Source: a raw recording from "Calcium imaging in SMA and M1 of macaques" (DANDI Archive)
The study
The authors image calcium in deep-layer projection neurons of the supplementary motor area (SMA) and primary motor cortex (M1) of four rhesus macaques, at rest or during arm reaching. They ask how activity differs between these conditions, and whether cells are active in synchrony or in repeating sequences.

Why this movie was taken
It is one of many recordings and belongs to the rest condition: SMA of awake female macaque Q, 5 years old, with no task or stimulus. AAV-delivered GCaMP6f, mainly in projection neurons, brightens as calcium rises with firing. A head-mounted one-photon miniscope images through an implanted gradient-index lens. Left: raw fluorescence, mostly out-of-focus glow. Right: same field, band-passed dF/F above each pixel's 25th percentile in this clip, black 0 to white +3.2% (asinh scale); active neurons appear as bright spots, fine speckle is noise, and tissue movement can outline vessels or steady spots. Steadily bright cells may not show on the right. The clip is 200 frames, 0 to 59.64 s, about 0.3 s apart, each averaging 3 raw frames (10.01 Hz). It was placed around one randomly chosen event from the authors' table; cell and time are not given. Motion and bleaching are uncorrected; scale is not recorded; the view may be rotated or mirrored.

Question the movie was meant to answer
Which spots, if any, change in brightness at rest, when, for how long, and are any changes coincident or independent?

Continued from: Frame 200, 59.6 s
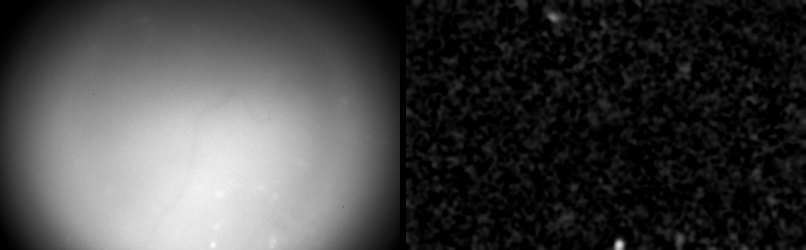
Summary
Projection neurons in the SMA turn spiking into calcium entry, which GCaMP6f reports as brightening; pumps then clear the calcium and the signal fades. With no task, most neurons stayed near baseline while a few became active in turn. One neuron peaked at about 1.5 s, and an edge neuron at 3.3 s. Another peaked at 8.4 s, followed by a compact cell at 9.9 s and a loose group of onsets from 10.5 to 12.3 s. One cell in the raw-bright cluster peaked near 16.5 s, and the neuron of 1.5 s fired again, more strongly, near 23.5 s. Most transients decayed over 2 to 4 s. The longest bout emerged at 27.3 s, peaked at 32 to 34 s, declined from about 36 s and reached noise only near 54.5 s, probably through sustained, then tapering, firing. A cluster cell that had been raised from about 2 to 17 s climbed again from 50 s and was strong from 53.6 s to the end.

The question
The movie answers this partly. Several compact sources clearly changed at rest, from about a second to roughly 27 s, and the strongest ones mostly ran independently: the frames at 9.9, 18.3 and 30.6 s each show a different dominant cell. Some onsets did coincide, notably at 10.5 to 10.8 s, 22.2 to 22.5 s and 43.5 to 43.8 s, and each of these fell on a rise of about 2% in the glow of the whole field. Across the clip, local onsets matched rising glow more often than random time shifts gave (about 2% of shifts did as well), but a second rest recording from this animal showed no clear match. In mouse striatum, such diffuse signal reflected collective spiking (PMC6338468); here blood flow, breathing or movement could also cause it, so synchrony is suggested, not shown. No repeating sequence was evident, although one minute is too short to exclude one. Slow drift of under a pixel produced several false sources beside raw-bright spots, above all along the far margin. The 0.3 s sampling and the display ceiling limit exact timing.

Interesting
1. The longest-active neuron was almost invisible in raw fluorescence before its bout, then showed a faint raw spot at 30.6 s. Low resting calcium or modest indicator content could leave it dark until it fires. The brightening is clear; the cause is uncertain. Comparing resting brightness with transient size across many recordings, after motion correction, would test this.

2. Several sites were active more than once: one edge neuron at 1.5 and 23.5 s, the soma beside it at 0.0 and 12.0 s and weakly at 51.5 s, and a cluster cell at 0.0, 12.3 and 16.5 s. A few neurons may return to activity repeatedly at rest. I am fairly confident of the strong repeats, less so of the weak one. Longer motion-corrected traces, aligned to small body or eye movements, could show what accompanies these returns.

3. A thin extension accompanied the compact cell at 9.0 s, weakened as the cell dipped, returned at 9.9 s and then faded before its soma. It is probably a dendrite clearing calcium faster because of its small volume, but falling signal could mimic this. Two-photon imaging of soma and dendrite together would settle it.

